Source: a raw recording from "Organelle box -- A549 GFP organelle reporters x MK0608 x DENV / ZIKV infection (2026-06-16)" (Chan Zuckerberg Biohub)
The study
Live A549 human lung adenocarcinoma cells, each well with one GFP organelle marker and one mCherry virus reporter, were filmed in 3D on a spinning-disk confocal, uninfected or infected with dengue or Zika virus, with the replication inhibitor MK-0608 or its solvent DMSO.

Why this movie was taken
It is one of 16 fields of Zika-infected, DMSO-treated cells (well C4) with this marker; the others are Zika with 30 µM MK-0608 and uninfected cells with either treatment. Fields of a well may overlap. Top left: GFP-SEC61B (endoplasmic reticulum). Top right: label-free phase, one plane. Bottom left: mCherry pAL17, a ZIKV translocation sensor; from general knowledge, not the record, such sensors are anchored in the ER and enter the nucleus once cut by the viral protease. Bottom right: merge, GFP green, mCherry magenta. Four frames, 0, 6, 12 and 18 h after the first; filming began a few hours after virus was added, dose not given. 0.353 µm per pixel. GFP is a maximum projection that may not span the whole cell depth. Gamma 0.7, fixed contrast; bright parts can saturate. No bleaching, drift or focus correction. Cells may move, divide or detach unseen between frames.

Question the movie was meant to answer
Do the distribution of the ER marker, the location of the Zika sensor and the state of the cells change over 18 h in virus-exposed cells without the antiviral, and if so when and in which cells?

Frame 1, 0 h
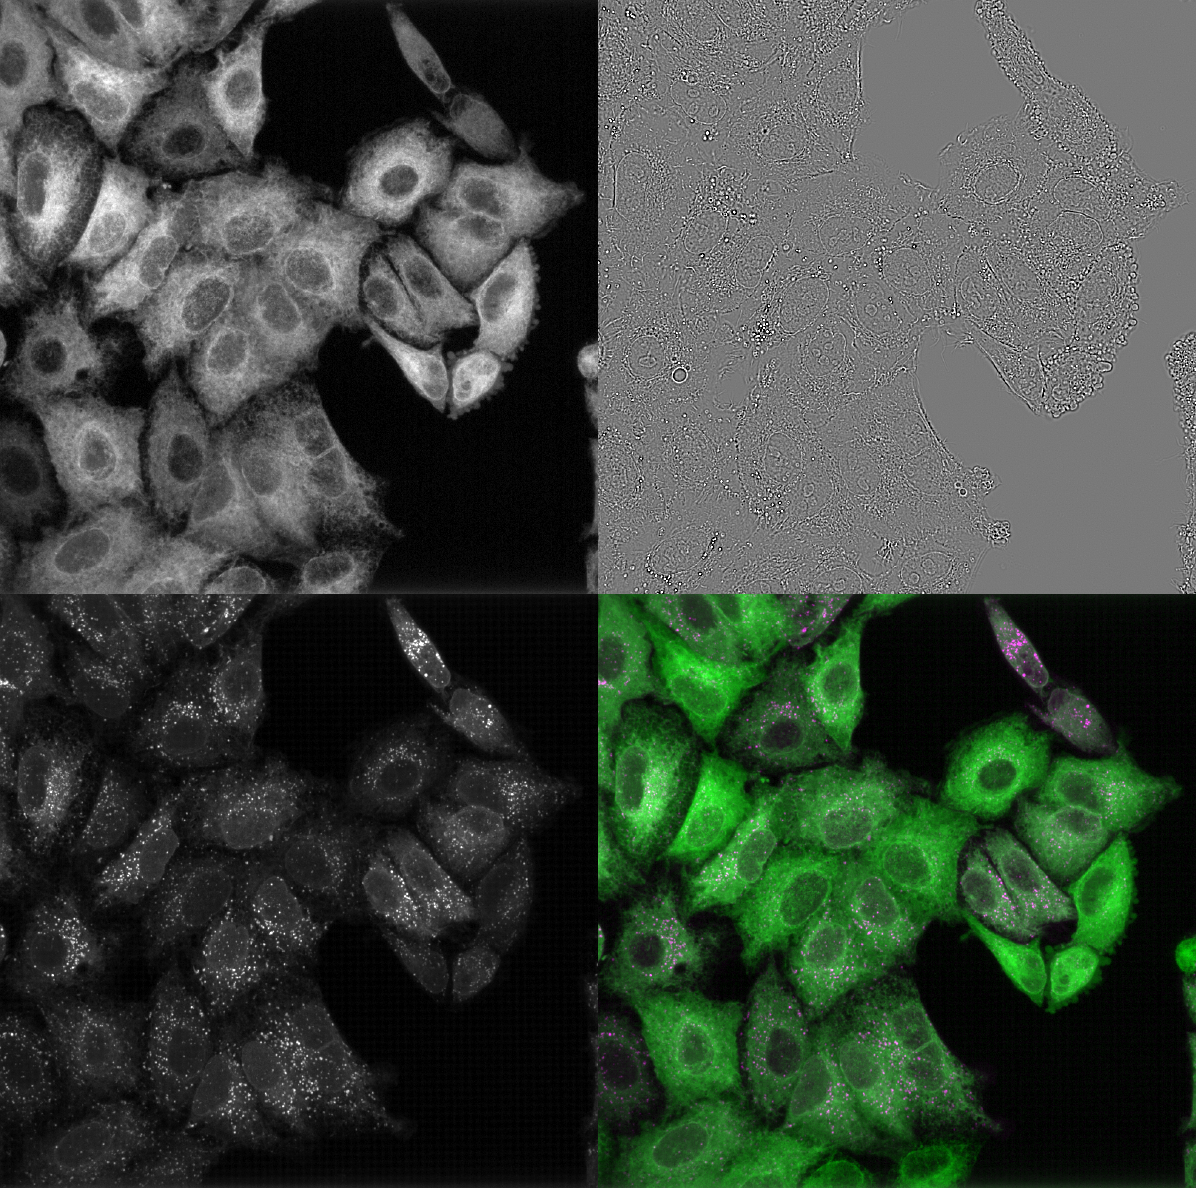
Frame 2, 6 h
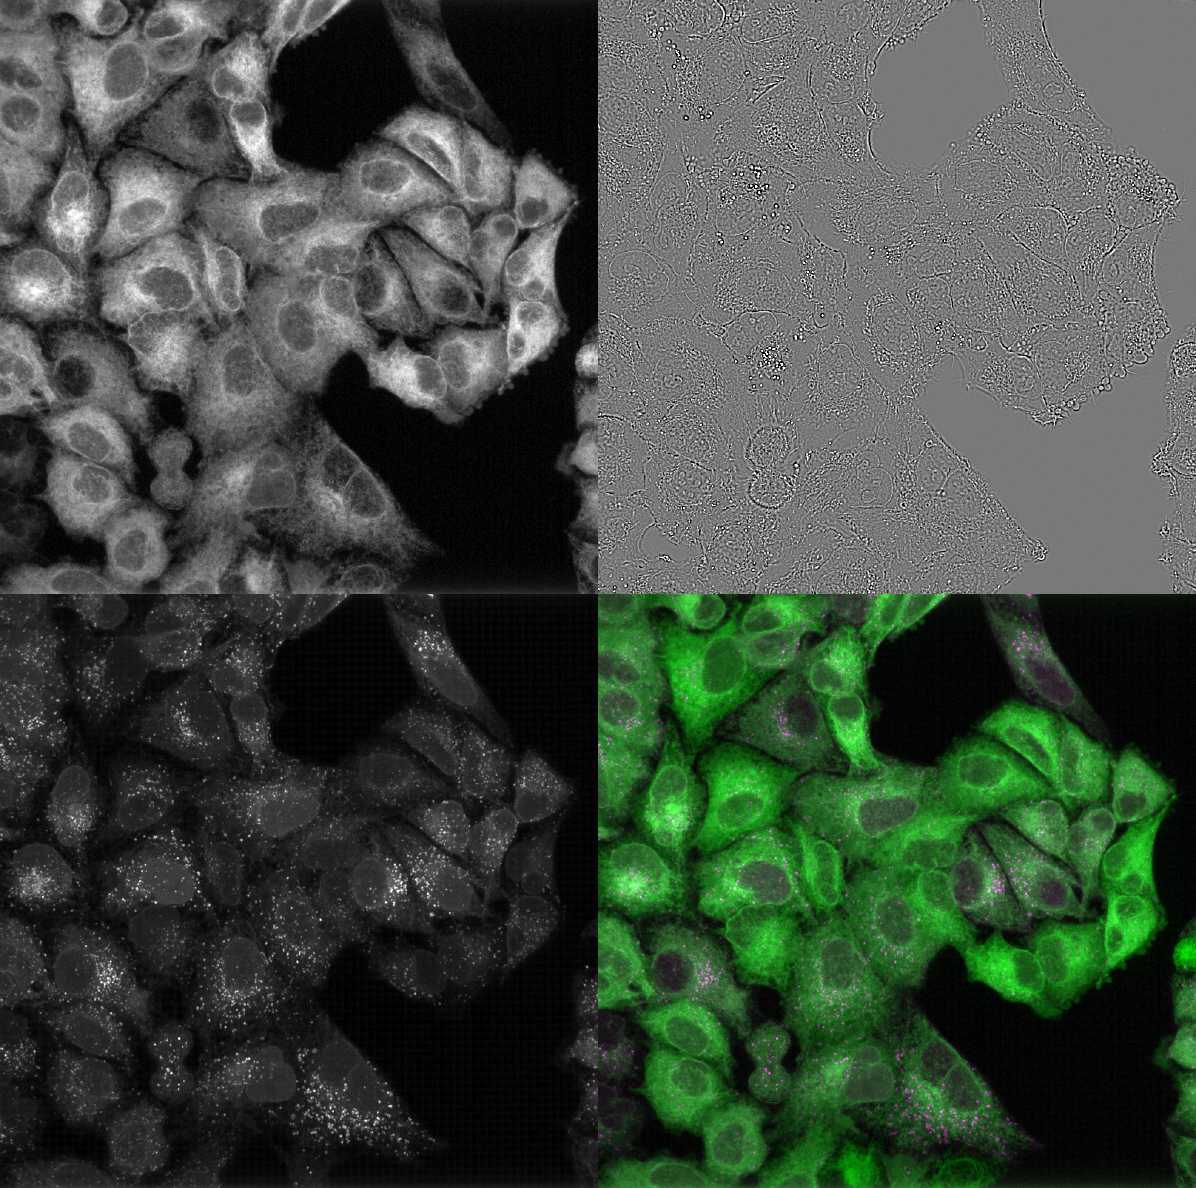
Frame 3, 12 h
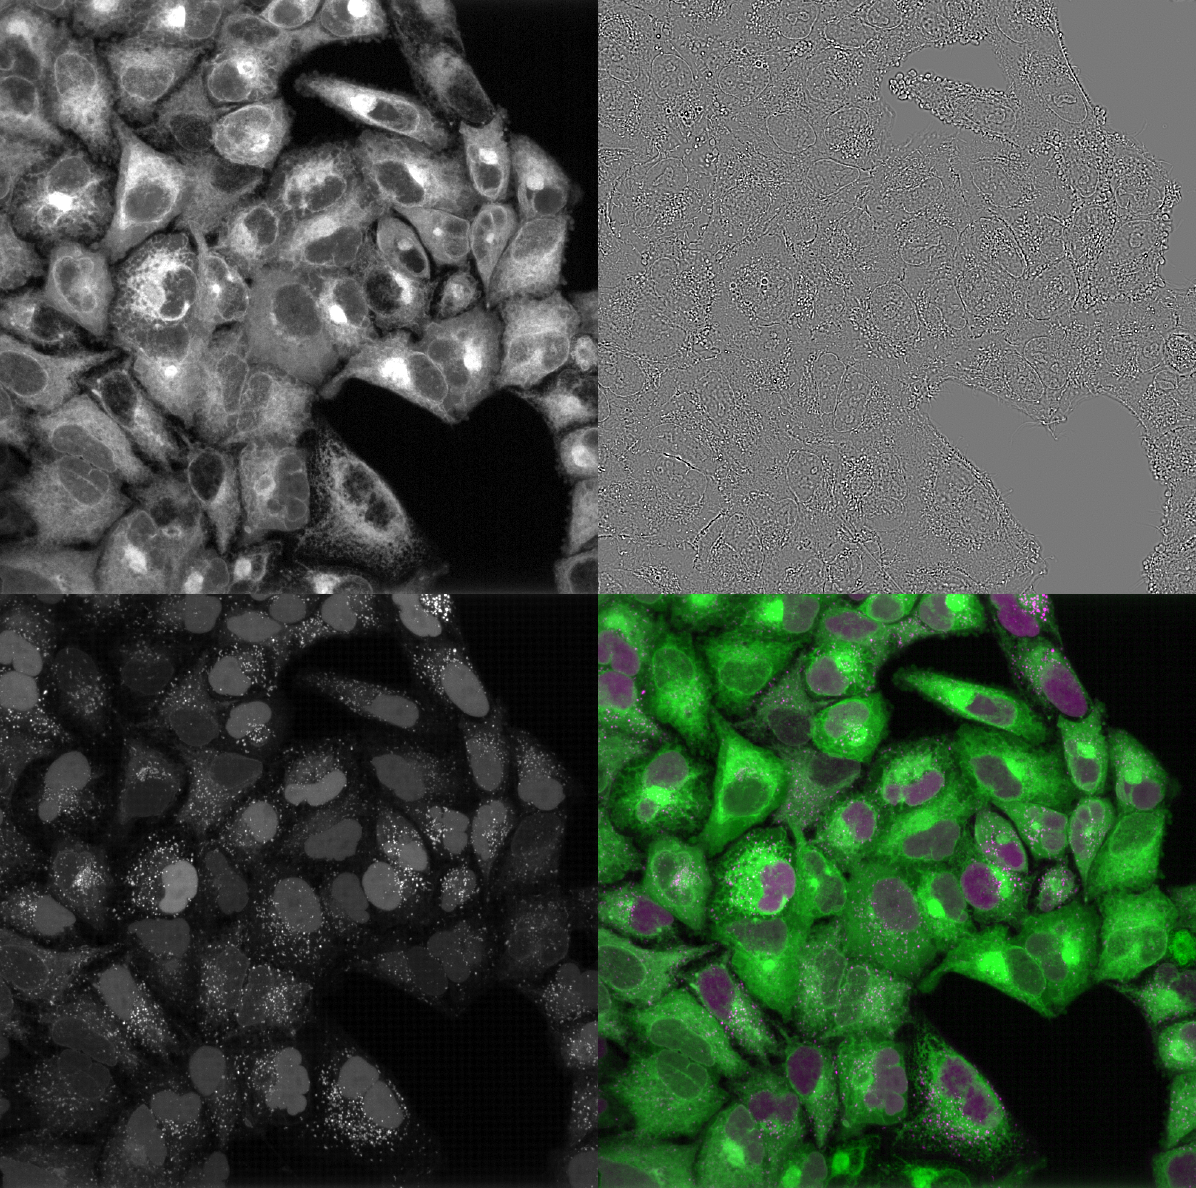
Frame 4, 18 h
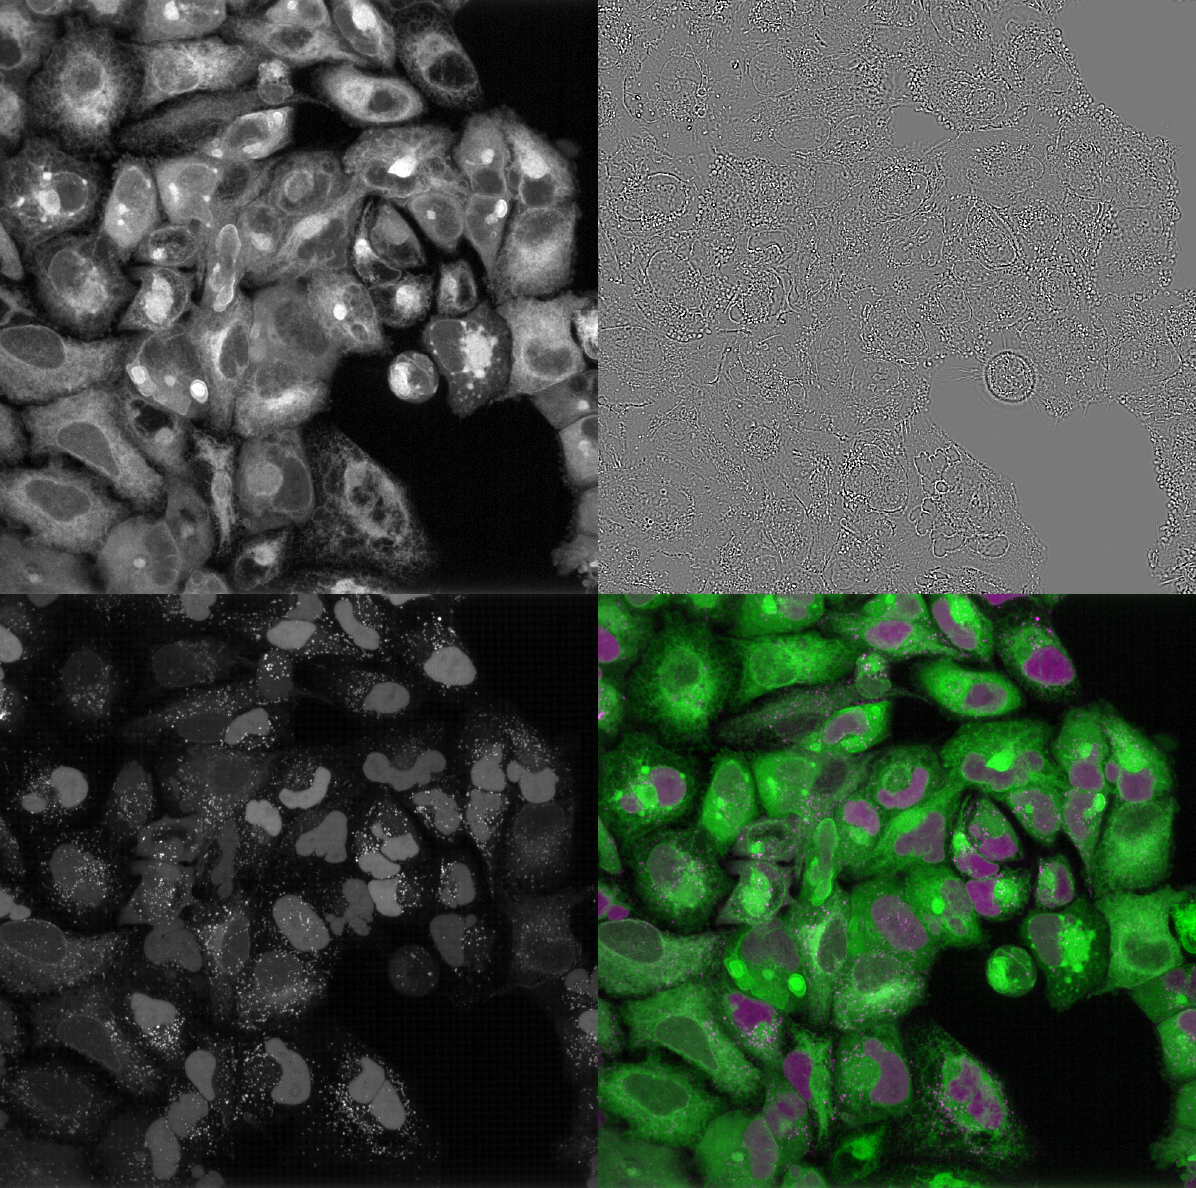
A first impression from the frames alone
Nuclei wrap closely around condensed ER bodies, and the fit tightens from 12 to 18 h. Frames: at 12 h several sensor-filled nuclei are dented beside SEC61B masses; at 18 h some are crescents or lobed with the concave side facing a rounded ER body. Established: Zika gathers ER beside bean-shaped nuclei in other cells. Inference: a compacted membrane body may be stiff or well enough anchored to indent the nucleus, or a cytoskeletal cage may shape both. A mechanical role for virus-remodelled ER would be worth knowing. Uninfected A549 nuclei can be lobed too, so the matching curvature is the informative part.

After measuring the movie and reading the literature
Some Zika-infected nuclei bend around compacted ER bodies
In Zika-infected human lung cells, about two thirds of dented nuclei (32 of 47 at 18 h) have their dent filled with denser endoplasmic reticulum, and the dent became clearly deeper in 6 of 12 cells followed for six hours, a nuclear shape already described for Zika-infected cells.

The decisive control could not be run: uninfected nuclei had no outline independent of the ER channel, and my ER-based outline failed its own check. So it is not shown that infected nuclei are more concave than uninfected ones, or by how much their dents match ER better.

What is seen is this. In Zika-infected A549 cells the evenly spread endoplasmic reticulum condenses beside the nucleus by 12 h. At 18 h many nuclei are kidney-shaped, crescent or horseshoe-shaped, with the hollow facing a rounded SEC61B body. The two named cells are as described. In a third, the ER mass sits against a nearly smooth nucleus at 12 h and the nucleus is bent round it at 18 h. No such bodies are visible in two uninfected fields, though lobed nuclei are.

Nuclei were outlined from the sensor alone. In three fields of one well, 32 of 47 measurable dents at 18 h, and 28 of 38 at 12 h, held at least 1.25 times the ER signal around the rest of the nucleus; mean angular rank was 0.73 and 0.70. Against this, 15 of 47 dents were not ER-rich, the brightest ER lay within 45 degrees of the dent in only 9 of 22 checked nuclei, and dents lie near the dense central ER, so chance may exceed 0.5. Cells on MK-0608 with a moved sensor were dented as often (29 of 58) with a similar rank, 0.68.

Of 12 hand-matched cells, 8 lost solidity between 12 and 18 h, 6 clearly, 3 did not change and 1 rose. Only 3 of the 6 clear cases had an ER-rich dent at 18 h, and the ER ratio fell in two. 'Tightening' therefore holds for a minority. A maximum projection and six-hour gaps could make some of it.

The likeliest account is the Zika viroplasm maturing beside the nucleus. In SNB19 cells the nucleus is already reported as 'typically distorted into a concave bean-like shape' beside it (PMC8699624). In A549 cells a vimentin cage, with a microtubule cage around vesicles and nucleus, is reported (PMC13288479), and could supply the force. Stiffness of the ER body, anchoring and cages are all untested here, and the lower-central nucleus was lobed already at 6 h.

What remains new is the order in living cells, ER mass first and bending later, clear in one cell. It is a lead; the core finding is in print.

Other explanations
1. ER fills hollows already present: A549 nuclei are naturally lobed; lower-central nucleus lobed at 6 h; drug-treated cells are dented as often (29 of 58 vs 48 of 91). Against: one cell with mass first and horseshoe later. ~30% as main cause.
2. Microtubule, centrosome or vimentin cage shapes both: published cages fit. Untested here; ~45% as the proximate force, and compatible with the best explanation.
3. Nuclear softening, shrinkage or early death: projected area fell in 10 of 11 cells, some cells round up. Does not predict ER-facing dents; ~15% as main cause.
4. Measurement geometry, projection, merged nuclei: dents lie near dense central ER, which can raise rank above 0.5; touching nuclei make false notches. Could explain part of the statistics, less so the crescents visible by eye; ~10%.
5. Engulfed cell: the round bodies show no nucleus of their own; ~2%.

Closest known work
Nearest: PMC8699624 (opened, passages): ZIKV in SNB19 cells; ER compacts at 12 h p.i., mature viroplasm by 24 h (79% of infected cells vs 23% at 12 h), mostly toroidal, 'the nucleus is typically distorted into a concave bean-like shape adjacent to the viroplasm' (text cites Figure 1a-e,h and Movie S1). Microtubules at its core and around it. Same: ER body and matching concave nucleus. Differs: passages read describe fixed, immunostained cells; no single-cell deepening or curvature measurement in them.
PMC10754076 (opened, passages): live super-resolution of ER clusters merging into a perinuclear compartment, abstract says independent of microtubules and actin; passages read do not treat nuclear shape.
PMC13288479 (opened, passages): ZIKV/WNV in A549; viral vesicles at the MTOC in a vimentin cage, MT cage around vesicles and nucleus; searched terms found no denting.
PMC7708840 (opened, passages): crescent of dense ER in ZIKV-infected cells (the crescent is ER, not nucleus).
PMC13517270 (opened, passages): NS3 alone builds a similar compartment at the nuclear periphery.
PMC9640912 (opened, passages): live ER plus cleaved nuclear reporter; no denting in passages read.
Left as new: only the same-cell order of events, clear in one cell.

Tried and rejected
First automatic sensor masks took in puncta, ER and merged nuclei and gave mixed ranks (18 h C4 fields 0.63-0.69; peak ER within 45 degrees in 7 of 16, 7 of 17 and 6 of 15 dents); replaced by seeded and homogeneity-filtered masks. A GFP-trained classifier for uninfected nuclei failed its bias check on infected nuclei: IoU 0.62, solidity 0.90 vs 0.94, ER match lost (rank 0.52). So the uninfected rank (0.50), the dent-frequency comparison (22 of 43 vs 20 of 82, p=0.005) and the infected-versus-uninfected match tests are not used. Overall solidity did not differ from controls (p=0.16). It is not shown that infected nuclei are more concave. Hand-matched cells were not chosen at random.
Could the display create it? GFP is a maximum projection, so ER above or below a notch can look as if it lies in it, and a turning nucleus can become a crescent; 3D data are needed. Gamma was undone before ratios; about 0.1% of main-field GFP pixels saturate at 18 h, which would lower ratios. Six-hour gaps hide the order of events and allow mismatched cells.

